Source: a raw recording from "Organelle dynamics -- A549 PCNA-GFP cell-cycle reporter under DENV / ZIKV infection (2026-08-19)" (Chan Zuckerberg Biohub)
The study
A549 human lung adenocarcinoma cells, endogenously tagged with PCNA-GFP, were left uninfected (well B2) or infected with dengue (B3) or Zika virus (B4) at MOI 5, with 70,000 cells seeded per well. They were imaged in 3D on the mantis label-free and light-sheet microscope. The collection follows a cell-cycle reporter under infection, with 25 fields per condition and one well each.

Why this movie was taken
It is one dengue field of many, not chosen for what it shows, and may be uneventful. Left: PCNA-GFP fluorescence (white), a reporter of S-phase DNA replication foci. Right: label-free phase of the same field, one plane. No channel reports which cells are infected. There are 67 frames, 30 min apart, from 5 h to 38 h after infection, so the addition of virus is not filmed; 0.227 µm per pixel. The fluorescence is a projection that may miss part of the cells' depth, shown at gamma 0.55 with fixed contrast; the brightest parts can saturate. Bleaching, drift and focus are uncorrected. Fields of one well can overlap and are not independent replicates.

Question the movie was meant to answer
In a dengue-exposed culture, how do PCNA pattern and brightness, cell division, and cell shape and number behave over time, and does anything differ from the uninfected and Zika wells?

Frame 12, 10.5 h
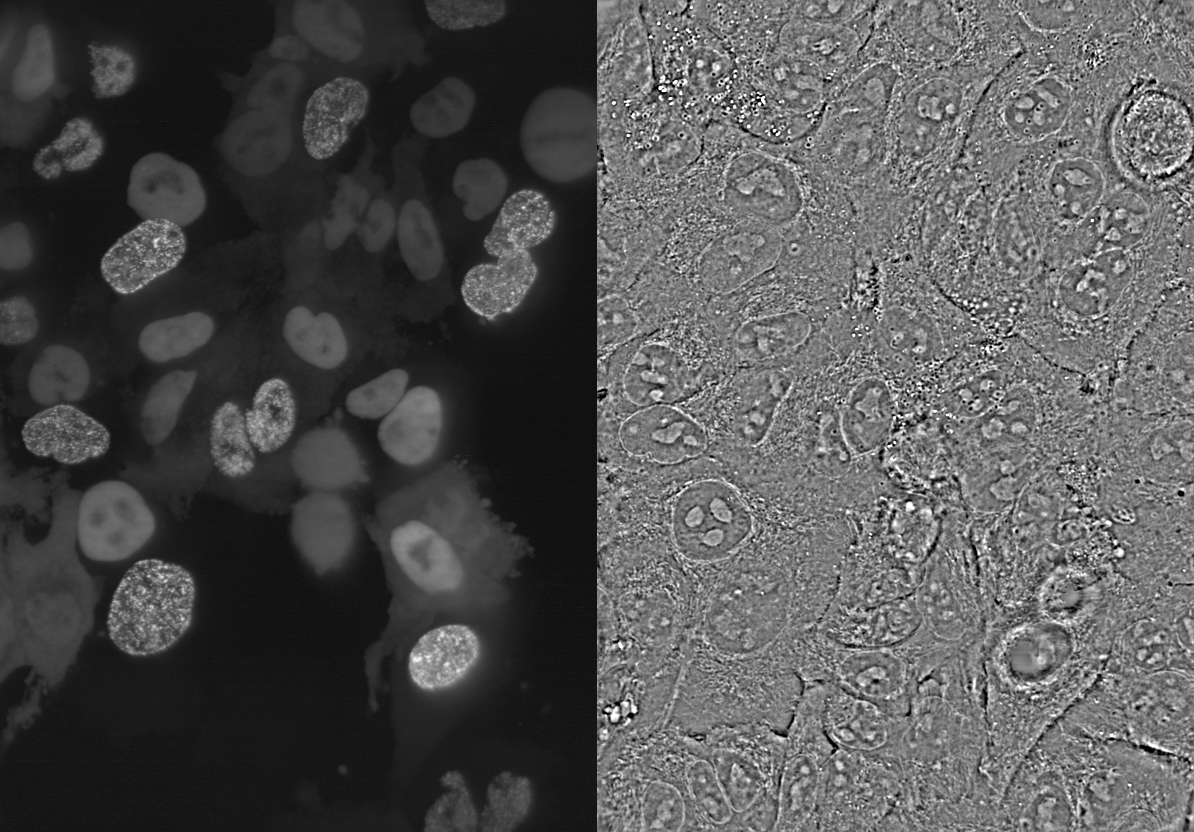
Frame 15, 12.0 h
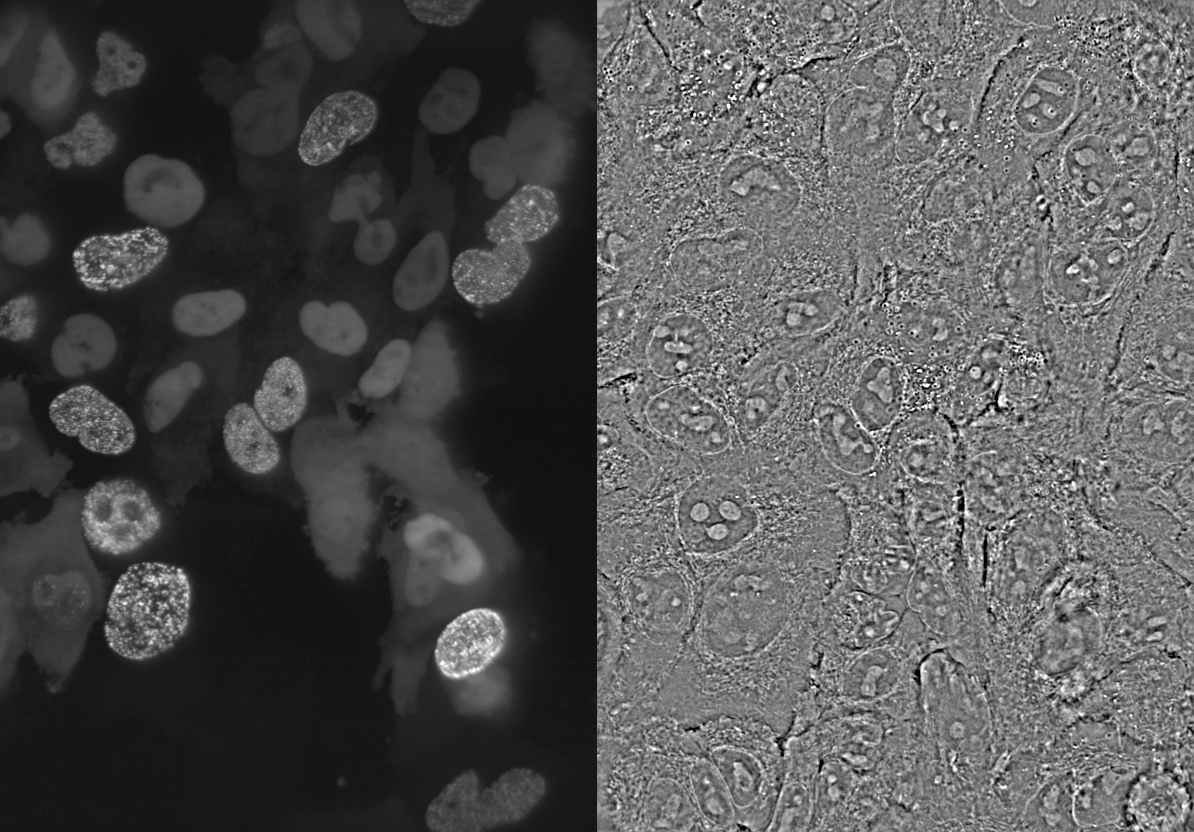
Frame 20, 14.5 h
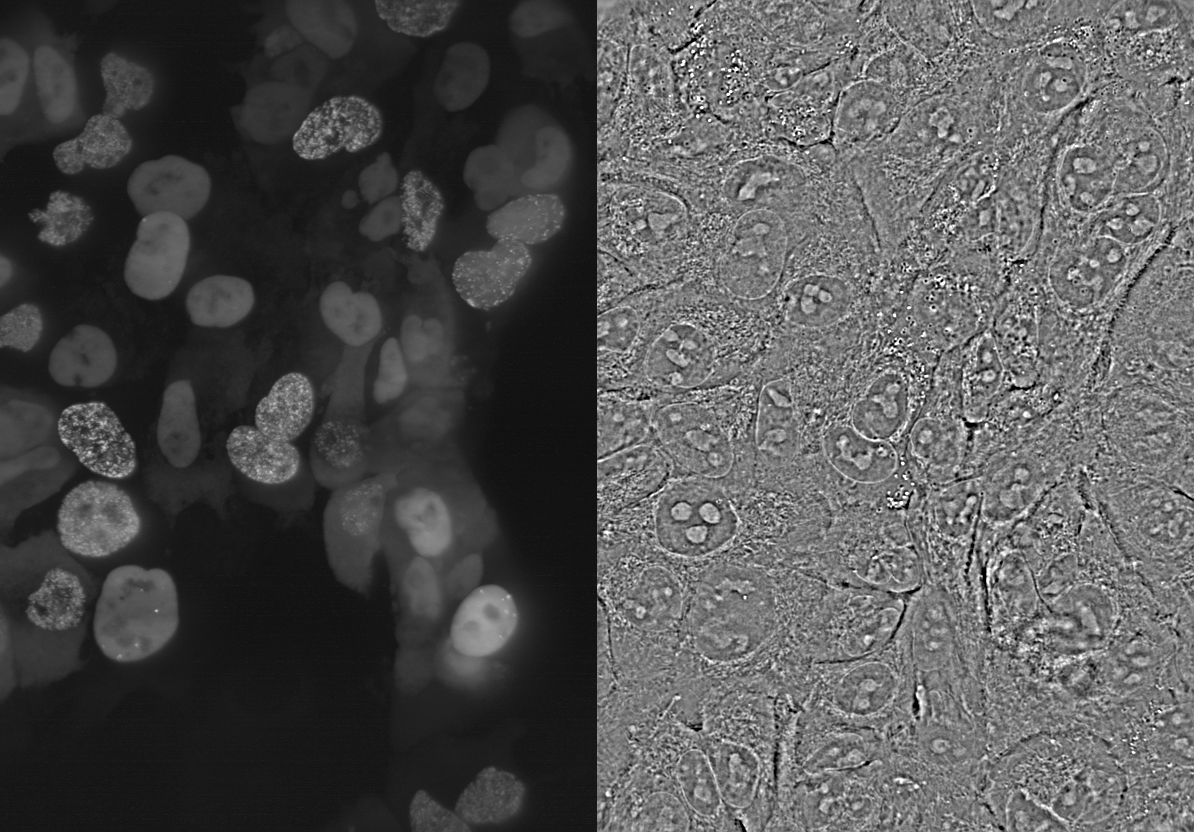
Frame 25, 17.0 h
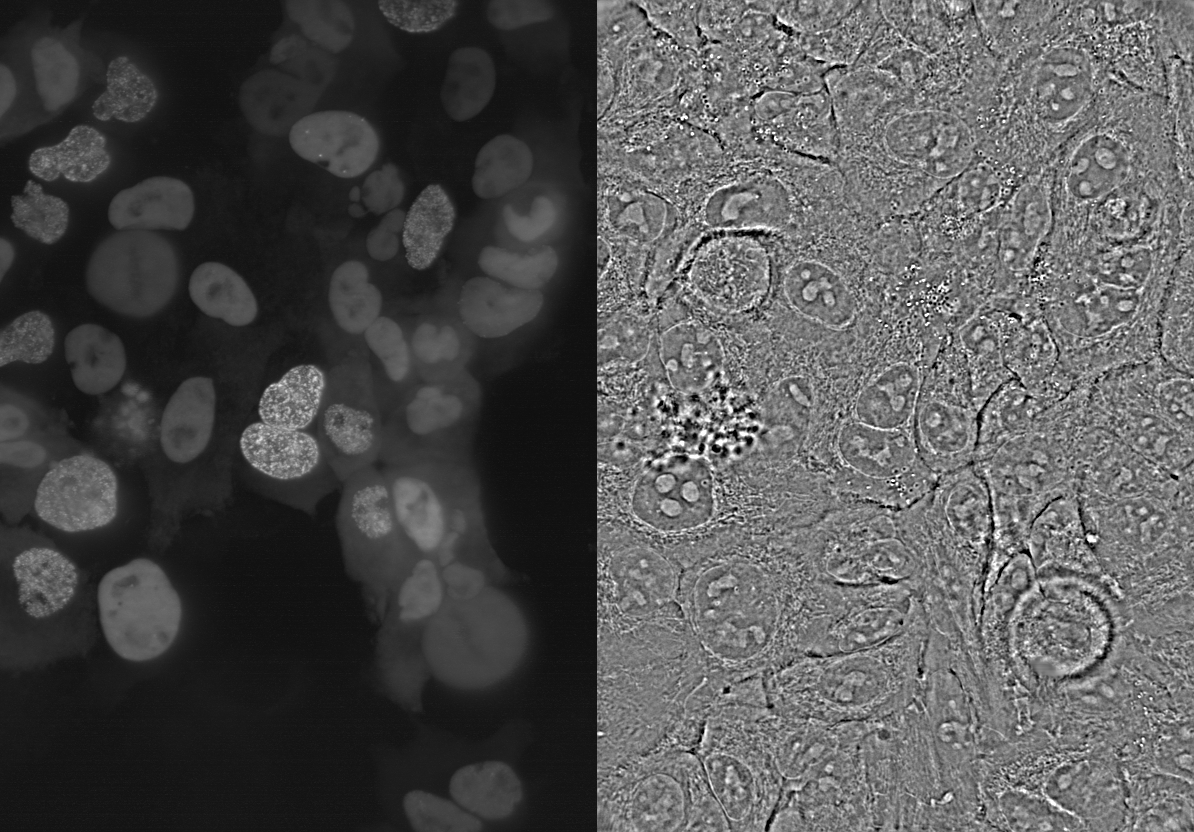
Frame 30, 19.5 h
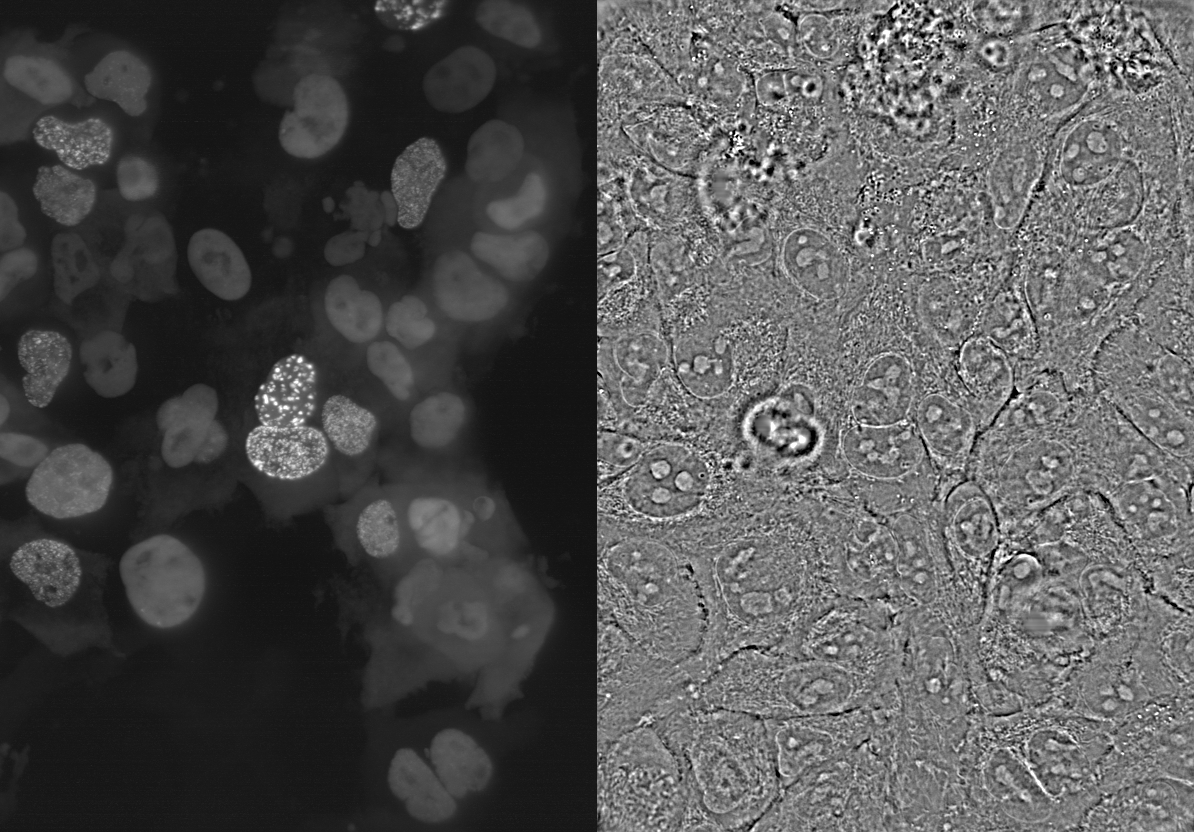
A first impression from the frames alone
Probable sisters stay matched through a whole cycle: S entry, S exit and mitosis each within about 30 min, about 27 h after their mother's mitosis. Seen: the two cells that gain foci together at 14.5 h can be followed as the nucleus beside the central pair and the nucleus by the gap. Both coarsen at 31-32 h, both drop to rim pinpoints at 33.0 h, and they round at 37.5 and 37.0 h. The notes treated these last divisions as two separate cells. Inference: they are sisters from the 10.0 h metaphase, so inherited state set their timing while neighbours died around them. Sister correlation is known in healthy cultures; such tight matching through a very long S phase amid widespread death is less expected. Identity is least certain at 11-14 h, when PCNA is diffuse.

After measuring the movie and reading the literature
Two sister cells kept matched cell-cycle timing
In one dengue-exposed field, the two daughters of one filmed division started copying their DNA, finished, and divided again within half an hour of each other about 27 hours later; sister matching of this kind is already known, and this is a single pair.

What could not be tested comes first. There is no infection marker, no 3D lineage, and no sister-versus-neighbour comparison over many pairs. The claim I keep is one of one: the single filmed sister pair that I could score through a whole cycle matched at all three transitions.

The mother is in metaphase at frame 11 and has two daughters at frame 12. Phase shows both daughter nuclei through the hours when PCNA is diffuse. I followed each to its own mitosis. Both show clear foci at 14.5 h, one with specks at 14.0 h. Focus indices peak at 32.5 h and collapse in the same frame, 33.0 h. Metaphases are at 37.0 and 37.5 h. An S-phase nucleus touching one sister keeps its foci at the collapse, although the S-phase neighbour of the other fragments in that frame. The projection could move a faint focus by about a frame, but is unlikely to produce the agreement.

Inherited timing is plausible, not shown. In favour, an uninfected pair entered S at frames 35 and 36, and a probable second pair in the dengue field entered at frames 59 and 60 after about 23 h. Against, a second uninfected pair entered three frames apart, and the first uninfected pair separated at S exit, one sister leaving at frames 65-66 and the other still replicating at the end. So S entry matched within a frame in two of three firmly tracked pairs, and S exit in one of two. Unrelated neighbours coincided as closely. A rough null puts 7 of 95 detected S-exit pairs within one frame, but the detector missed the focal cells. A touching pair of unfilmed origin began S nearly together and parted by more than 7 h.

The long S phase does not point to dengue. It lasted about 18.5 h here, but one uninfected daughter took about 15.5 h and her sister more than 15 h. These cells may not be infected at all.

Sister correlation of phase durations is established in human cells (PMC6423720). In cisplatin-treated cultures sister timing and fate remain correlated and are not explained by proximity (PMC6299096). No paper accompanies the record, and I found no flavivirus lineage study. What remains new is one clean instance in a dengue-exposed culture. The deciding test is the archive's lineage graph: sister against distance-matched neighbour differences across all fields and wells.

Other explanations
1. Chance agreement between cells sharing only a birth time: about 15%. SEEN: detected S exits fall within one frame in 7 of 95 within-field pairs and in the same frame in 1 of 95, so one match is not rare; three successive matches are less expected. That detector missed U and G themselves, so the null is rough. In other6 a long-resident neighbour entered S at frame 36 with a pair-A daughter, and another at about frame 60, closer to one pair-B daughter than her own sister was.
2. Local or field-wide cue: about 3%. U and G were about 365 px (83 µm) apart at S exit and the S-phase nucleus touching G did not exit; against this, the S-phase neighbour of U fragmented at that same frame.
3. Mistaken identity: about 2%; phase covers the diffuse-PCNA gap.
4. Shared infection state (both spared or both infected): compatible with the main explanation, not testable without a marker. A long S is not evidence for it: one uninfected daughter took about 15.5 h and her sister more than 15 h.

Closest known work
Nearest, opened (passages): PMC6423720, Chao et al. 2019. Same: phase durations highly correlated between sisters in every human cell type tested. Differs: not dengue-exposed A549. Left as new: only one instance in a dengue-exposed A549 culture.
PMC6299096, opened (passages): colon cancer cells with cisplatin; sister division and death times correlated, fates shared about 80% of the time and not explained by proximity. Same: matching in a dying culture. Differs: drug, no replication foci.
PMC6039982 (abstract only): A549 under a toxin, pedigree-tree correlations. PMC6303304 (abstract only): sister-cell correlations under chemotherapy. PMC5464964 (abstract only): endogenous PCNA reporter.
No dengue or Zika lineage study appeared in the searches made.

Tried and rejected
Automatic nearest-neighbour tracking lost U after frame 46 and G after about frame 51, so hand anchors replaced it. The automatic S-exit detector found 33 events in six movies but missed both focal exits and one of two simultaneous exits at frames 33-34 in other6, so it failed its positive control and serves only as a rough null. Dengue-specific long S: not supported. Equal S exit forcing equal mitosis: in other6 two neighbours left S together at frames 33-34 yet were in metaphase at frames 39 and 44. Zika (other9), other5 and other7 were surveyed only at every fourth frame, and other3 closely only early, so no absence is claimed. Not every division in the main field was scored.

